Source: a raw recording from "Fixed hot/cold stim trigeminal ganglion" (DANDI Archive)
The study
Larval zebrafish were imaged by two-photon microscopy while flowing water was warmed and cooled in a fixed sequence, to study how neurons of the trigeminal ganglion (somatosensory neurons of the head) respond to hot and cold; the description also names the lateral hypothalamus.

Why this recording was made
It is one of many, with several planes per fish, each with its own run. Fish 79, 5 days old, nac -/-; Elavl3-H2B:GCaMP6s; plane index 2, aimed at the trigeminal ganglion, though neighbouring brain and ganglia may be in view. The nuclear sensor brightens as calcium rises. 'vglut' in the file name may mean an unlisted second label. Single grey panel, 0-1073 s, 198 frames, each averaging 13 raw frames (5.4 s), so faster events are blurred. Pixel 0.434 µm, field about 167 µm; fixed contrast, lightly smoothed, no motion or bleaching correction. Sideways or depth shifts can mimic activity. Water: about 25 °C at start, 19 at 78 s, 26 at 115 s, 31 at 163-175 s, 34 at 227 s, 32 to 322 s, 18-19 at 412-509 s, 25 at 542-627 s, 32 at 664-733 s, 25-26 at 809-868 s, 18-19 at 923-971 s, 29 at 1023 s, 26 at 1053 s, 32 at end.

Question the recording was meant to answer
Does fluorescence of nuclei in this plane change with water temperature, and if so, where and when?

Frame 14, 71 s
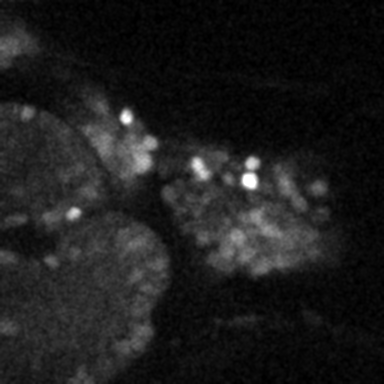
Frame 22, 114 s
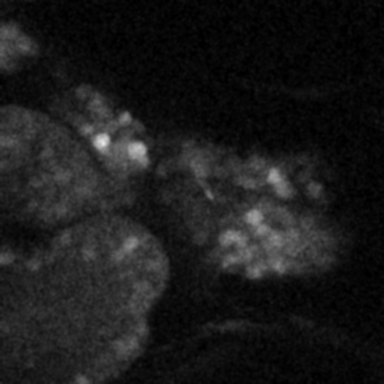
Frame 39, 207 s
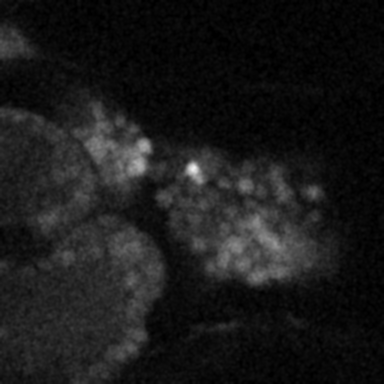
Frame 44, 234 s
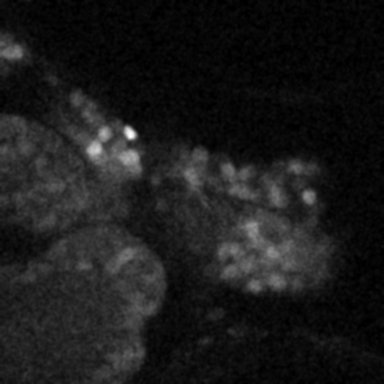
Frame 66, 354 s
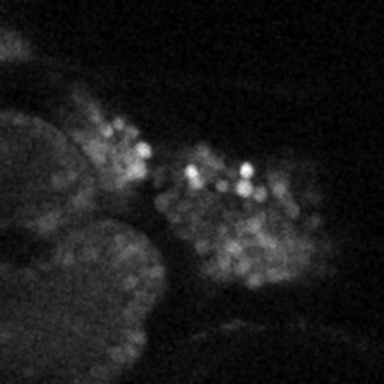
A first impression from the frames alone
Cold-activated neurons start soon after each cooling begins, at very different absolute temperatures. Seen: the lower upper-edge neuron begins to brighten near 24, 30, 29 and 24 °C in the four main coolings (about 33, 338, 763-784 and 871 s). It loses signal while the water is held near 18-19 °C or 25-26 °C, with its nucleus still in place. Inference: these cells read falling temperature, or continuously reset their threshold to recent temperature. Established: the zebrafish genome lacks TRPM8, so the transducer of such a relative-cold signal is open.

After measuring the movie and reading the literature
Some fish cold-sensing cells follow recent cooling
In one young zebrafish, at least four nerve cells of the head brightened while water fell from 32 °C through about 27-28 °C yet stayed dim when it was held at 25 °C, so they report a drop from recent temperature rather than one fixed cold temperature; how they do so, and how common such cells are, remains open.

First, what is missing: no test here separates three mechanisms, none touches a channel, and the adapting model did not generalise to other fish (better than a fixed threshold in 25 of 43 cells, predictive in 5 of 43). The claim is therefore kept to a few cells.

Cold-sensing neurons can report the temperature itself or the drop from what they were used to. The first reader saw the second in nuclei at the upper edge of the presumed trigeminal ganglion. The pixels back the observation. The lower nucleus begins to brighten near 24, 29-30, 28-30 and 24 °C in coolings that start from about 24, 32, 32 and 25 °C. It is dim in the 25.3-25.7 °C hold although already rising at 29.4 °C in the second cooling, and fades to baseline by about 490 s with water still at 18 °C. Control nuclei 40-85 px away changed by 0.03 at most.

Choosing cells by the first cooling alone gives 6 in this movie. Of these, 5 of 6 begin the second cooling hotter than 26.2 °C and are quiet at 25 °C; 4 of 6 are brighter while falling through 26.2-28.7 °C than in either hold, in both tested coolings (15 of 54 unselected cells pass in the second; p 0.007). Two of five other movies repeat this (7 of 9 and 3 of 9); three do not reach significance (7 of 19, 1 of 5, 0 of 1). Pooled: 22 of 49 against 65 of 340.

A fixed threshold predicts later coolings badly for the three named cells (R2 0.08-0.40) against about 0.6 for an adapting baseline, and slow skin makes it worse. One neighbour, F, goes the other way. A rate detector does as well or better in two of three named cells; a desensitising threshold does as well in two. 'Resets its threshold' is thus one of several readings. Responses are also smaller from 32 to 26 than from 25 to 19 °C, so level or rate still counts.

Could processing produce it? Averaging 13 raw frames blurs onset by one 5.4 s frame, at most about 0.8 °C on the steepest cooling, far below a 5 °C gap. Clipping hides peaks and the start of decay, not onset. Smoothing may mix touching nuclei, so the pair is less secure. There is one plane and no depth correction; tissue follows temperature with a 20 s delay, which can fake weak cells, not a fourfold change beside flat controls.

For biology this is expected: cool coding by size of change is known in mouse cortex, with adapting afferents cited there. What remains is a fish example. No source paper could be checked.

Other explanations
Fixed threshold plus thermal lag: for L, its upper neighbour and P1, about 3%. A lagging sensor would need about 130 s to equalise L's onsets (arithmetic), yet cooling-1 onset comes about one frame after that ramp. For F it is not rejected (held-out 0.44 against 0.32-0.38 for adapting and desensitising models), and for other fish not rejected by fits.
Threshold near 29-31 °C that desensitises: about 35% as mechanism. Fits L and P1 as well as an adapting baseline (0.61, 0.58 held-out) but the upper neighbour worse (0.27).
Rate-of-cooling detector: about 25%. Held-out 0.54, 0.70, 0.64 for L, upper neighbour, P1, better than the adapting baseline in the last two; fails for M (-0.10) and F (0.12). No equal start temperature was given at separate rates, so it cannot be settled here.
Sideways or depth movement: about 5% for the main response of L; larger for weaker cells: 15 of 54 and 24 of 54 unselected main-movie cells passed the brightness test in coolings 2 and 3, which shows how often focus or unselected responders can pass.
Temperature dependence of the sensor: about 2%; should affect all nuclei and not decay in a cold hold.
Flow or touch from switching: about 5%, untested directly.

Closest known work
Nearest opened: PMC9946826 (mouse cortex, two-photon). Same: cool responses reflect size of change, often transient; it says primary afferent and spinal responses depend on adapting skin temperature, and that fly neurons behave alike. Differs: mouse, cortex, seconds-long steps. What is left as new is the same property in a few larval zebrafish ganglion cells.
PMC7468449 (opened; review): cites Brenner 2014 'A dynamic set point for thermal adaptation requires phospholipase C-mediated regulation of TRPM8 in vivo' (PMC4197096, not openable; title only) and Madrid 2009 on variable thresholds of trigeminal cold neurons (title only).
PMC5392520 (opened): mouse cold C-fibres, sustained or falling responses in cold; no varied start temperature in passages read.
PMC12222022 (opened): mouse trigeminal coding, mainly heat and pinch.
PMC13398745 (opened): TRPM8 in amphibians; passages read did not address loss in fish, so the TRPM8 claim for zebrafish is unverified here.
PMC9701816 (abstract only): fly cool cells.
No zebrafish cold-afferent paper turned up in this collection, so absence is weak evidence.

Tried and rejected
Fixed threshold with free lag: rejected for the named cells, not for F. Movement as whole cause for L: rejected. First strict detector: 11 cold cells in main and rec_16127444, 1-4 in three others, 0 in rec_16127448. Cooling-regressor selection: 22 of 22 pairs hotter in cooling 2, now set aside as biased. Replaced by selection on cooling 1 alone. Onset counting outside the main movie: set aside for its false-onset rate (28 events in 49 cells x 2 holds). Generalising the adapting model to other fish: failed. Separating rate, adapting baseline and desensitisation: not possible. Small 1-2 °C coolings as extra evidence: set aside for focus. No heating-correlated cells above 0.5, but that filter was not validated on a known case.

